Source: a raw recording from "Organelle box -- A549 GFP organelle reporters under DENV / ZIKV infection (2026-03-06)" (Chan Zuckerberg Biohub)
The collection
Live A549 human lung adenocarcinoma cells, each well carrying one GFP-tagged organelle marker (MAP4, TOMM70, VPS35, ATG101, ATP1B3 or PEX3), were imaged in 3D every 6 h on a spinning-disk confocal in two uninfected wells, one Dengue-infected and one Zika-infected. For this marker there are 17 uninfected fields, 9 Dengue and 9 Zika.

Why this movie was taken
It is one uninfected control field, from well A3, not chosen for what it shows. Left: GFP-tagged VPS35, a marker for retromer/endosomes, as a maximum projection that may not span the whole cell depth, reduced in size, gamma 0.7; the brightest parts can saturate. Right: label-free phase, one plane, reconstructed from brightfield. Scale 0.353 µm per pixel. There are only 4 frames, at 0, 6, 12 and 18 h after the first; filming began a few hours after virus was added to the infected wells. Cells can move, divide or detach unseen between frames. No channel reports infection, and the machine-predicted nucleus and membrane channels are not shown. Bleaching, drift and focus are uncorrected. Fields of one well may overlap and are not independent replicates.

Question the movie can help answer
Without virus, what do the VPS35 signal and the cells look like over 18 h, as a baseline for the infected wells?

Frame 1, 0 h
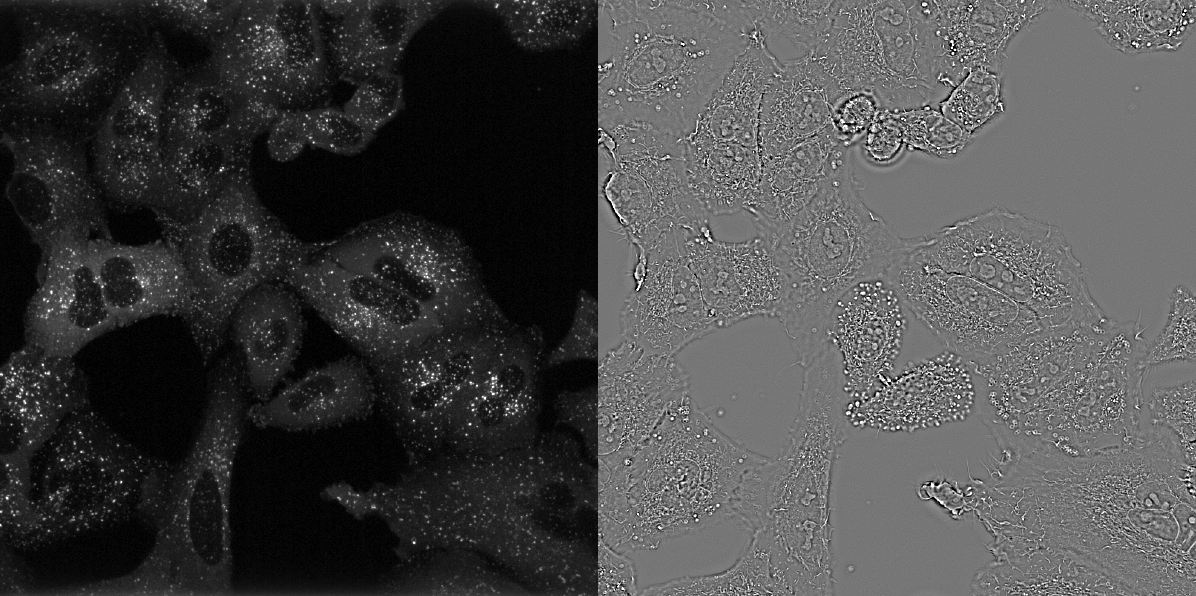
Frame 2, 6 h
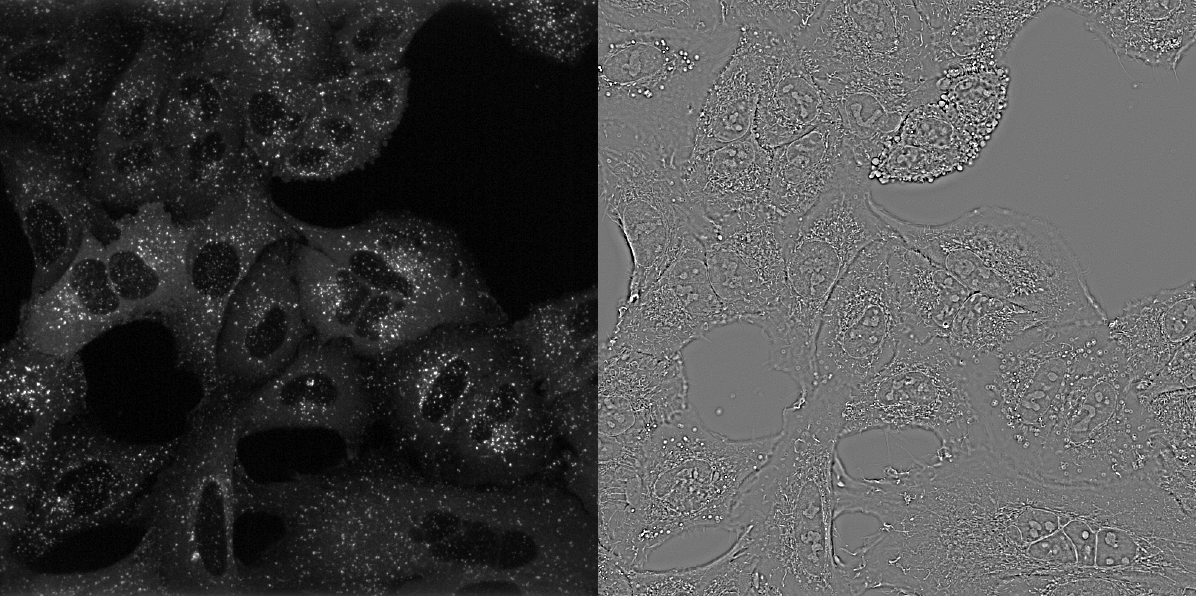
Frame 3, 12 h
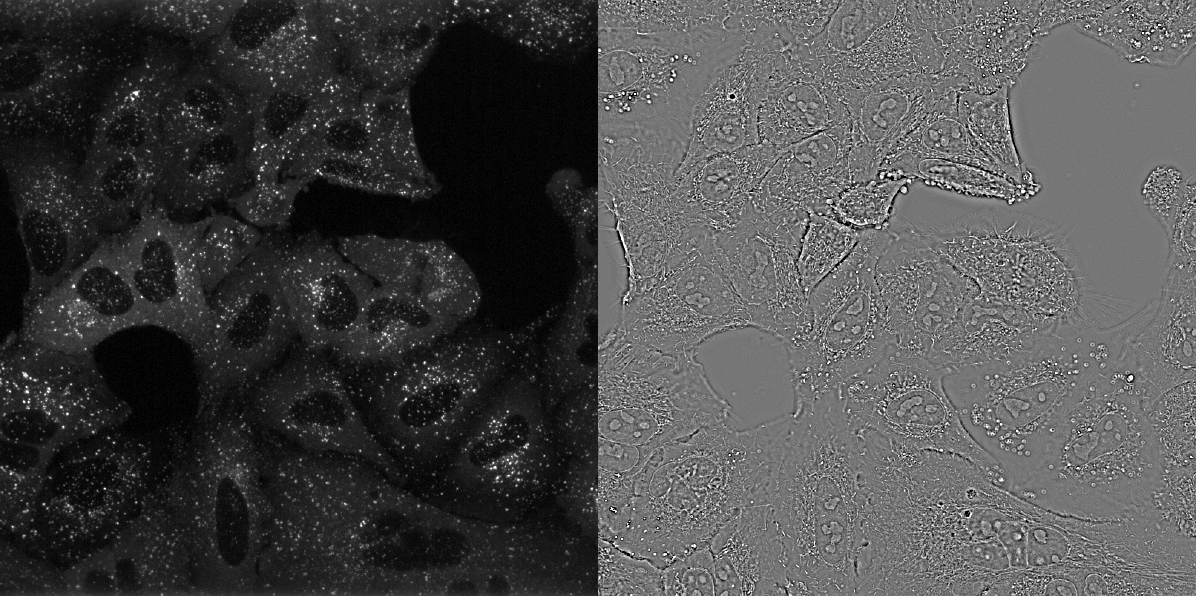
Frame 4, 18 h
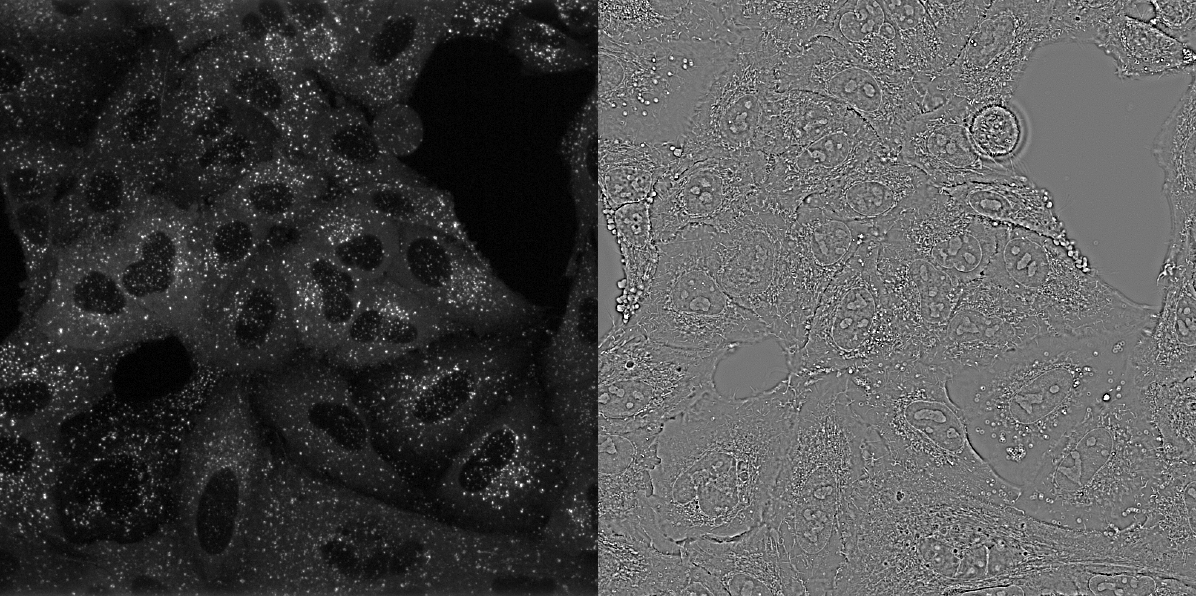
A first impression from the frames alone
Adjacent cells carry retromer clusters on nuclear faces that point away from each other. At 6 h the two small nuclei of the probable daughters lie close together, and their VPS35 clusters sit on opposite outer sides. The two cells that replaced the flat neighbour repeat this at 18 h: one cluster lies beyond each nucleus, away from its partner. Mirror symmetry between sister cells has been described in other cultured cells, and spindle poles that end up on outer sides could gather endosomes there. However, the central pair already had this layout at 0 h and both members later divided, so contact-driven orientation of the centrosome or nucleus is a real alternative to recent division. The layout could be a division signature or a contact signature that must be separated from viral relocation of endosomes.

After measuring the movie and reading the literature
Endosome clusters face outward in touching cell pairs
In uninfected lung-cancer cells, endosome clusters of neighbours with nearly touching nuclei lie on the outer sides somewhat more often than expected, with 26 of 54 nearest pairs both outward, but partners show no detectable coordination and the cause (room, contact or recent division) is untested.

Two tests that would decide the cause could not be run. Divisions are inferred across 6-h gaps and too few to compare sisters with unrelated touching cells, and no label marks centrosomes or junctions. What follows is layout, measured in four uninfected fields; mechanism is inferred.

Of the four named cases, two are clear, one is weak and one could not be identified. At 0 h the central pair carries VPS35 clusters on opposite outer sides (172 and 175 deg). The flat neighbour is rounded at 12 h with a dark bar, probably a metaphase plate, and the two cells in its place at 18 h read 156 and 162 deg. The central sisters at 6 h are less even (172 and 110).

Raw vectors point away from the nearest nucleus in 87% of 110 nuclei, mostly because abutting nuclei leave little cytoplasm between them. After subtracting territory shape 66% are outward; diffuse GFP gives 70%. The bias sits largely at gaps under about 2 um. Both members are outward in 26 of 54 pairs against 23.3 expected by independence, so no coupling is detected, at low power. The granular phase texture lies on the same side (55% within 45 deg, chance 25%), so the clusters seem to belong to a general organelle mass.

Several results go against room alone. Puncta exceed diffuse GFP in the outward direction in 60% of nuclei (mean cosine -0.20) and in 68% of the closest neighbours (p 0.01), and the two clear pairs have far stronger clusters than their diffuse signal. The excess is not significant in the three other fields (56%).

Division fares no better. Both members are outward in 3 of 5 presumed sister pairs, one is wholly inward, and one Dengue pair is mixed. The layout is lost 6 h later in 2 of 2 outward pairs that could be followed.

Could the processing have produced it? A maximum projection flattens puncta above nuclei into one plane and does not report thickness, so the diffuse control is imperfect and blurred puncta may leak into it. Shared masks may inflate agreement between channels. Neither would by itself make the 3-9-fold density contrasts of the clear pairs. The frames are not averaged.

The nearest opened paper, on Golgi and centrosome in RPE1, shows compact Golgi in daughters but, in the passages read, no angle to the sister. RAB5 endosomes gather at spindle poles before mitosis, while centrosomes can move toward the bridge, which would predict the opposite side. The record has no paper. For infected wells the practical lesson is that one-sided clusters, outward or inward, occur without virus.

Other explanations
1. Contact-driven orientation of the nucleus or centrosome beyond room (about 20%). For: residual at gaps under 6 px and strong density ratios in some pairs. Against: not significant in the three other fields after diffuse subtraction; no detected pair coupling. Untested: no junction or centrosome marker.
2. Recent division leaves mirror clusters (about 15% as main cause). For: 3 of 5 presumed sister pairs both outward (about 2 expected at the general rate), and one follows a mitotic-looking cell. Against: 2 of 5 not, one of them wholly inward; lost 6 h later in 2 of 2 outward pairs that could be followed (main 172/110 to 151/57 to 86/55; other3 119/159 to 77/26 to 97/27); the 0 h pair has unknown history. A transient shorter than 6 h is not excluded.
3. Selection of striking pairs from a weak bias (about 5% as whole explanation, but a contributor).
4. Saturation, drift, bleaching: cannot set direction relative to a neighbour in single frames. Projection: see full report.
5. Viral relocation: not a cause in an uninfected well.

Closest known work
Nearest opened: PMC7290758 (passages). RPE1 cells; compact Golgi in daughters after mitotic exit, Golgi fragments near spindle poles in mitosis. Same: a compact juxtanuclear organelle cluster in daughters. Differs: Golgi, not VPS35; no angle to the sister in the passages read.
PMC6163544 (passages): RAB5 endosomes cluster at spindle poles at late G2/prophase, then disperse. Same: a route by which division could place endosomes. Differs: no post-mitotic outward layout in the passages read.
PMC8933627 (passages): HeLa and zebrafish centrosomes can move toward the cytokinetic bridge, with Rab11 endosomes. Same: position relative to the sister. Differs: direction is inward.
PMC10791920 and PMC8834581: search abstracts only; background.
From memory, not read: cadherins and contact orienting nucleus and centrosome (PMC2712957 was tried, not in the open collection); mirror symmetry of 3T3 sisters.
Left as new: only the measured VPS35 bias in touching A549 nuclei, weak and without a shown cause.

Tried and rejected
Automatic nucleus segmentation missed or split many nuclei, so nuclei were marked by hand and masks grown locally; masks still leak, and some close pairs are binucleate or lobed nuclei. Raw angles were rejected as a test because territory shape alone makes them point outward (87%). Peak-of-density angle was rejected as a main statistic: area alone often reaches it, and in close pairs it can pick up a neighbour's puncta (other2). Controls: nearest non-mutual neighbours mean cos -0.04 (55% outward), second nearest within 25 px -0.12 (61%), third nearest -0.02 (49%). Not run: sister versus non-sister statistics, infected versus uninfected statistics, direct nuclear off-centring.

